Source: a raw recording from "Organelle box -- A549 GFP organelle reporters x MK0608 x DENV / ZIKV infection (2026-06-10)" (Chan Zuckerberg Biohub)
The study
Live human A549 lung adenocarcinoma cells carrying a GFP organelle marker and an mCherry virus reporter are imaged with or without dengue or Zika virus, and with MK-0608, an inhibitor of viral genome replication, or its solvent DMSO.

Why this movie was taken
It is one of 9 fields of the uninfected, 30 µM MK-0608 condition, a drug control without virus; nobody chose it for what it shows. Top left: GFP-TOMM20 (mitochondrial outer membrane), a maximum projection that may miss part of the cells' depth. Top right: label-free phase, one plane. Bottom left: mCherry pAL40, a dengue infection sensor; from general knowledge, such sensors are anchored in the endoplasmic reticulum and move into the nucleus once cut by viral protease. Bottom right: merge, GFP green, mCherry magenta. Spinning-disk confocal, 0.352 µm per pixel. Only 4 frames, at 0, 6, 12 and 18 h after the first, so cells can move, divide or detach unseen. Fluorescence is reduced in size, with gamma 0.7 and fixed contrast; bright parts can saturate. Bleaching, drift and focus are uncorrected.

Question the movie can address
In uninfected cells given MK-0608, do the mitochondria, the sensor's distribution and the cells themselves change over 18 h, and if so how?

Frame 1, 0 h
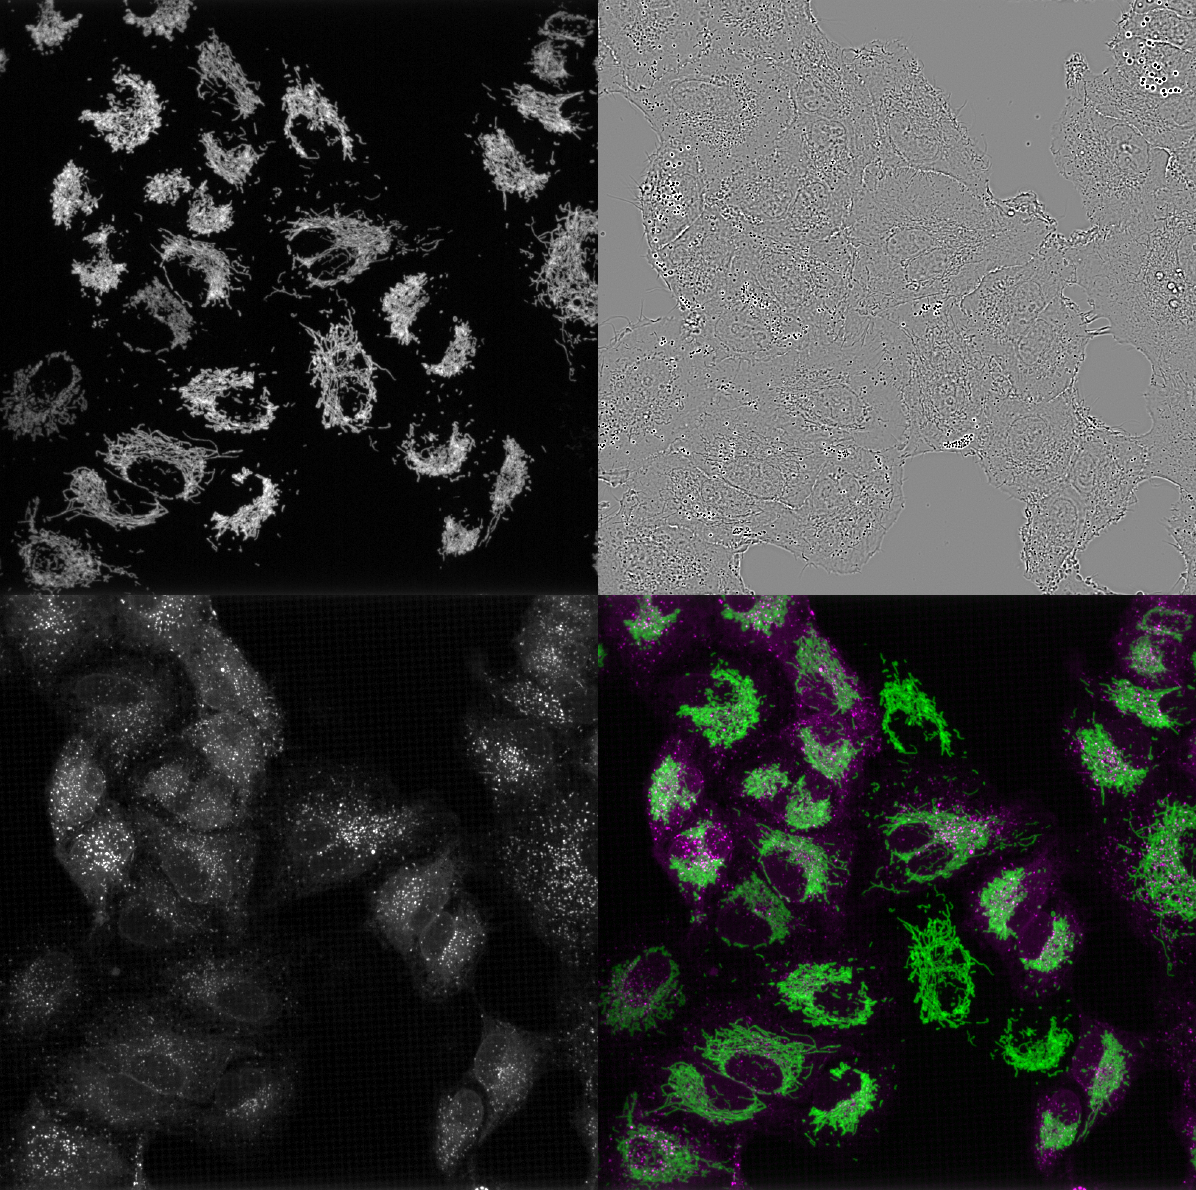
These A549 cells, lung epithelial cells that spread and adhere into islands, carry TOMM20 on the mitochondrial outer membrane, where it normally receives imported proteins. Mitochondria ride along microtubules and constantly fuse and divide, so their shape reflects that balance. The dengue sensor should stay on the ER unless viral protease frees it to enter the nucleus; with no virus, it has nothing specific to cut it. MK-0608 is a nucleoside analogue aimed at the viral RNA polymerase. Some related 2'-C-methyl ribonucleosides are also used by mitochondrial RNA polymerase, so this control asks whether the drug alone disturbs mitochondria or sensor.

At this first time point the cells look healthy: they are flat, with thin spread margins around cell-free gaps, and none is clearly rounded up or blebbing. Their mitochondria are mostly tubular and gathered in crescents or rings around the nucleus, long and separate in the broadest cells, densely packed in smaller ones, with a few short pieces in the periphery. Sensor levels vary widely, and several TOMM20-positive cells show almost none. Where present, it is diffuse with bright puncta near the nucleus, probably lysosomes holding acid-resistant mCherry, and no nucleus stands out as strongly filled. The time since drug addition is not given, so this is not necessarily an untreated baseline.

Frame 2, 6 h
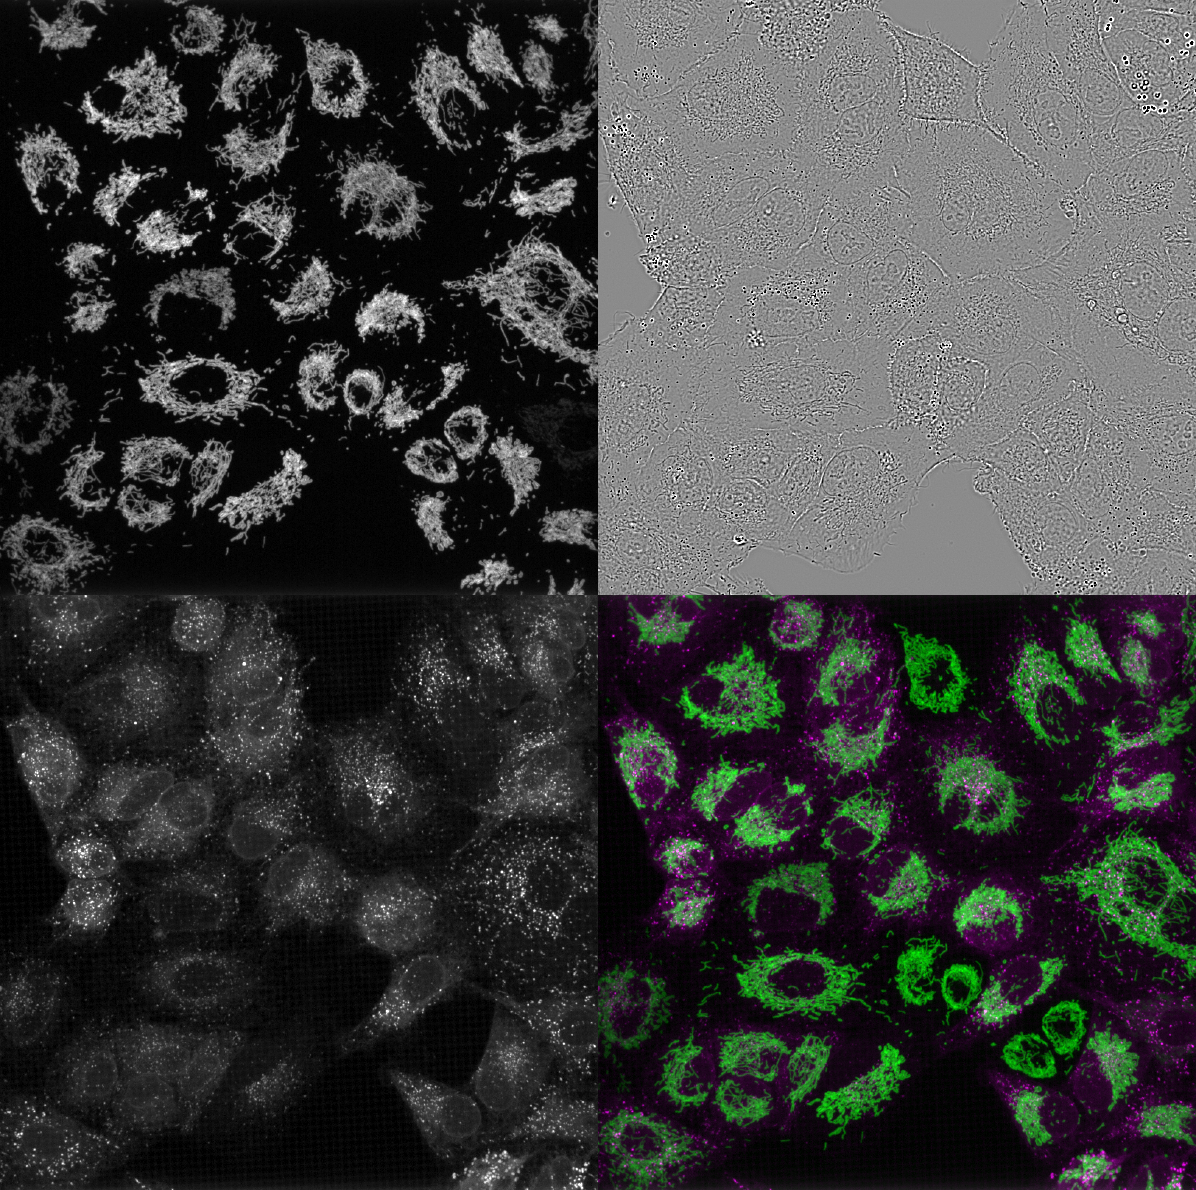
The culture is growing and spreading: the field now holds clearly more cells, and the margins have advanced to close the cell-free gap on the right-hand side and narrow others. Division probably explains much of the increase, although migration into the field adds cells too. The best evidence is two sensor-poor cells, each apparently replaced by a close pair of small, equally sensor-poor cells with mitochondria wrapped tightly round the nucleus, as expected of recent daughters. The neighbouring pair at lower left has likewise probably become a group of four. Mitosis itself fell between frames.

Mitochondria remain mostly tubular, so the drug has caused no general fragmentation or collapse. A few cells contain shorter, thicker or looped pieces, but such variation is ordinary and cannot be assigned to MK-0608 here. The sensor stays diffuse and punctate; some nuclei are faintly outlined, consistent with its ER pool continuing into the nuclear envelope, and none is strongly filled. That fits the absence of viral protease.

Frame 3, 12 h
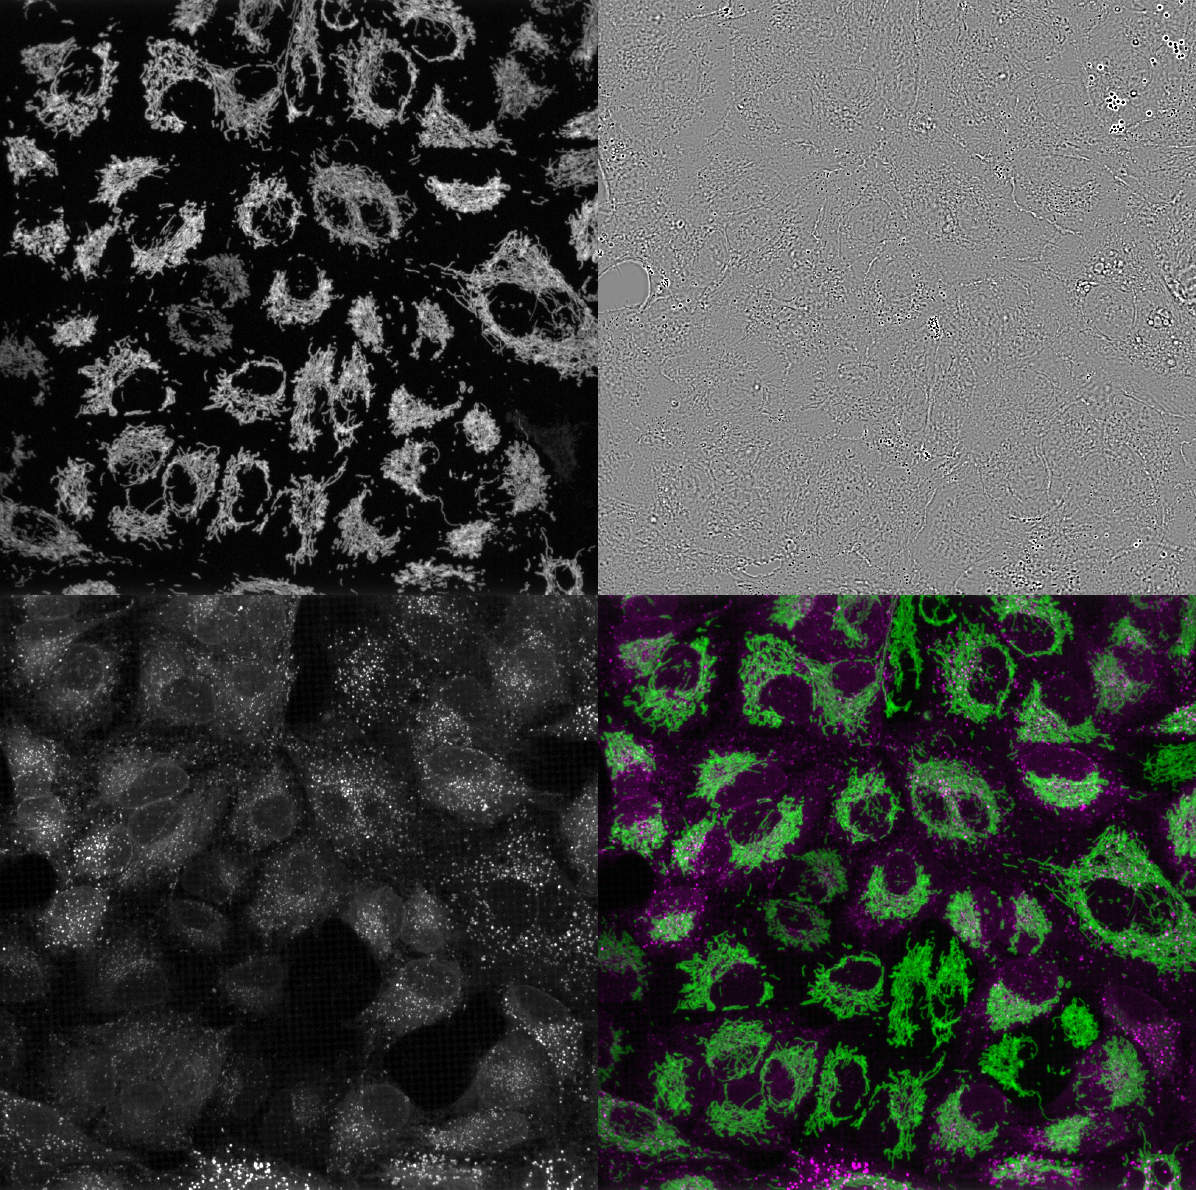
The culture keeps growing under the drug and has almost become a continuous sheet: the large gaps above and below have closed, leaving a small opening on the left and a thin sliver near the bottom edge. Division probably continues to feed this. The clearest case is a cell with unusually dim TOMM20, now replaced by two equally dim neighbours. A cell to its right, with a bright mitochondrial crescent, has likewise probably given two smaller cells with matching sensor levels. The small sensor-poor cells seen at 6 h no longer have tight perinuclear rings; in most, mitochondria have stretched into longer arrays or crescents, as expected when daughters respread and extend their microtubules. The very broad cell on the right persists undivided and appears binucleate: two nuclei lie side by side within one mitochondrial network. A second large cell, near the middle, also shows two nuclei, as it did at 0 h. Failed cytokinesis or cell fusion before filming would explain both.

Mitochondria remain mostly tubular, with long threads in several cells and short pieces and tiny rings in some small ones, so there is still no sign of general drug-induced fragmentation, although shape does not report respiration. The sensor remains diffuse and punctate without strong nuclear filling, and sensor-poor cells stay dark.

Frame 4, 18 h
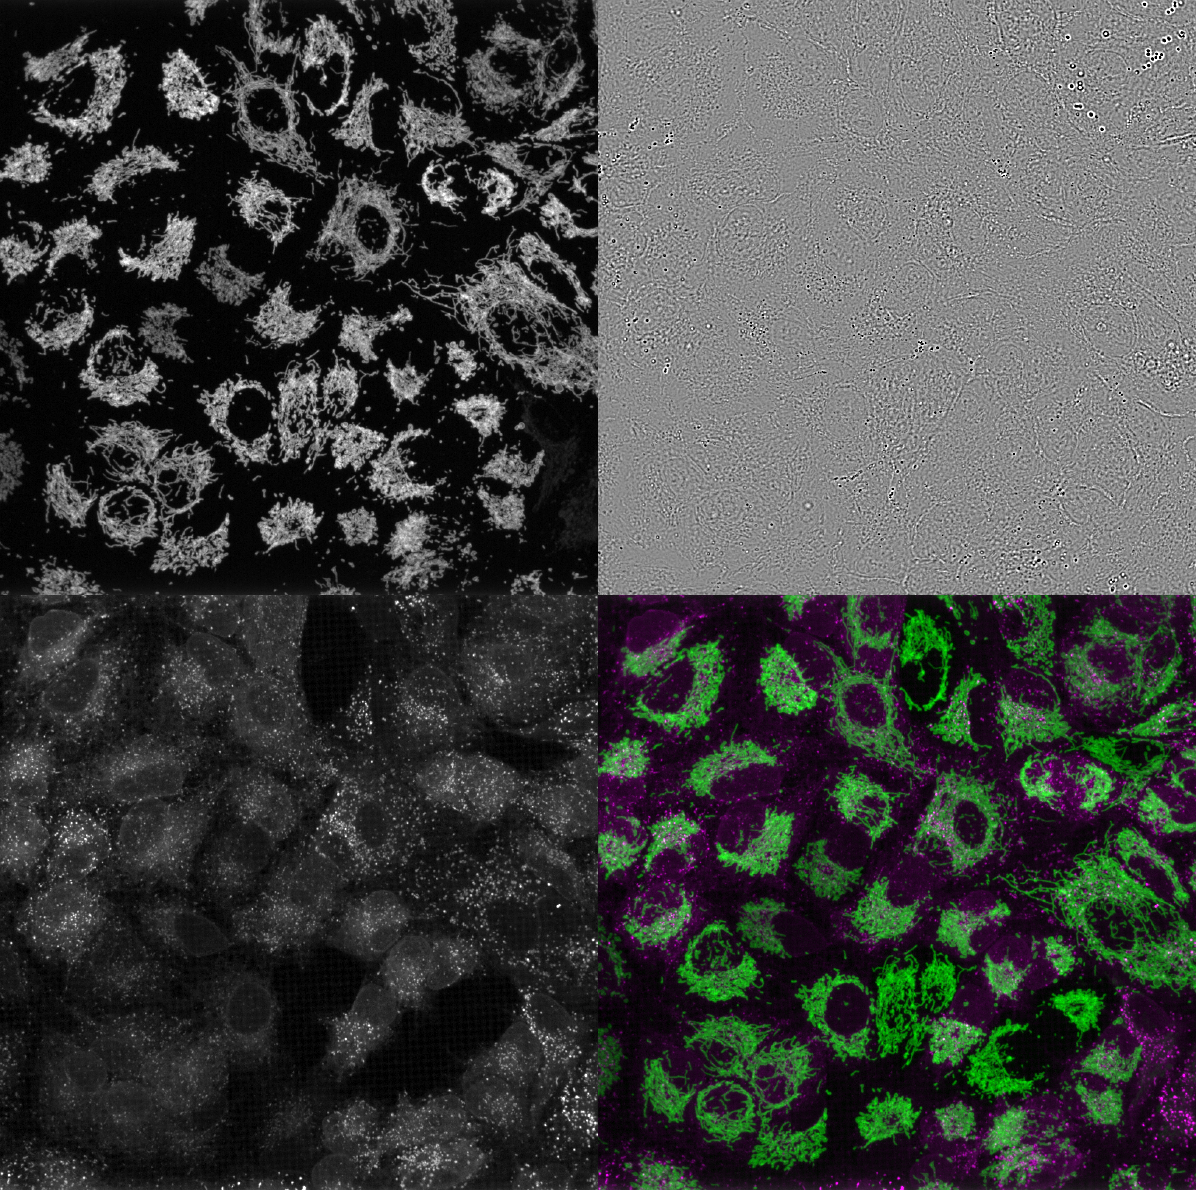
The A549 cells have closed the last openings, so they now form a continuous sheet, and they still appear to divide under the drug, although the number in view has risen only slightly since 12 h. The cell with the bright mitochondrial crescent at upper right is replaced by two small, equally bright clusters facing each other. The sensor fills two adjoining bodies there and outlines no clear nucleus in either, so these are probably very recent daughters whose mitochondria have not yet spread. A single cell at lower right may likewise have become two. The very broad binucleate cell remains undivided, with long threads.

Mitochondria keep the same mixture as before. Broad cells hold long tubules, while small cells, especially toward the lower right, hold short pieces, beads and tiny rings, either swollen or looped organelles outlined by TOMM20. Similar beads and rings were already present there at 12 h, and mitochondrial fragment size and the frequency of free tubule ends show no shift toward shorter organelles across the field. The slight local shortening at lower right is within the spread between parts of the field and may reflect which cells now occupy it. Fission, fusion and swelling therefore show no detectable net response to the drug in this interval.

The sensor remains diffuse and punctate, without strong nuclear filling, as expected without viral protease.

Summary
These A549 cells spread, crawl and divide until they form a continuous sheet, while fusion, fission and transport along microtubules set the shape of their mitochondria. At 0 h they form islands with mostly tubular mitochondria massed beside the nucleus, and about 18% of the field is cell-free. By 6 h this falls to about 6%, and close pairs with tight mitochondrial rings are probably recent daughters. By 12 h only two small openings remain, and mitochondria in most of those small cells have stretched out again, as expected of daughters respreading. By 18 h the sheet is closed. By rough count, including cells cut by the edge, cells in view rise from about 30 to 43, 55 and 58, probably through division plus migration, though no mitosis was clearly caught; most of the rise comes before 12 h. Mitochondria keep the same mixture throughout: long tubules in broad cells, shorter pieces, beads and tiny rings in some small ones. The sensor stays diffuse and punctate, never strongly filling a nucleus, as expected if no viral protease cuts it.

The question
Partly. All four frames show these cells growing under MK-0608, without general loss, rounding or collapse of the mitochondria. Measures of mitochondrial fragment size and free ends show no culture-wide shortening over 18 h. In two DMSO fields from another well the mitochondria, if anything, became shorter, so short pieces late in the film need no drug to explain them; one well per condition cannot establish a difference. The sensor keeps its broad distribution throughout, with no sign of nuclear release, whereas in a dengue-infected DMSO field many nuclei fill brightly from 6 h. There is no pre-drug field here, and dose timing is unknown. Related 2'-C-methyl ribonucleosides can inhibit mitochondrial RNA polymerase (PMC3499576), but TOMM20 shape does not report transcription or respiration. Six-hour gaps leave most lineages uncertain.

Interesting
1. Some TOMM20-positive cells carry almost no sensor, and their probable descendants stay dark from 0 to 18 h. The sensor may be silenced or absent in certain clones, which could then be miscounted as uninfected. The darkness is clear, the inheritance likely. Sorting dark cells, regrowing them and measuring sensor DNA and mRNA would test this.

2. One very broad cell with long mitochondrial threads appears to hold two nuclei and persists undivided while neighbours probably divide; a second large cell also shows two nuclei at 0 and 12 h. Failed cytokinesis or cell fusion before filming could explain them, and the broad cell may be senescent or simply between divisions. The paired nuclei are fairly clear, their origin a guess. Nuclear and membrane labels filmed every few minutes, EdU uptake and senescence-associated β-galactosidase would distinguish these.

3. Bright sensor puncta gather near the nucleus in many cells without infection, and also in uninfected DMSO fields, so the drug is not needed for them. They may be lysosomes that receive the ER-anchored sensor by autophagy and retain mCherry, which resists acid quenching (PMC3931630), or protein aggregates. The puncta are clear, their identity is not. LAMP1 co-staining, and bafilomycin or ATG5/FIP200 knockout, would test this.

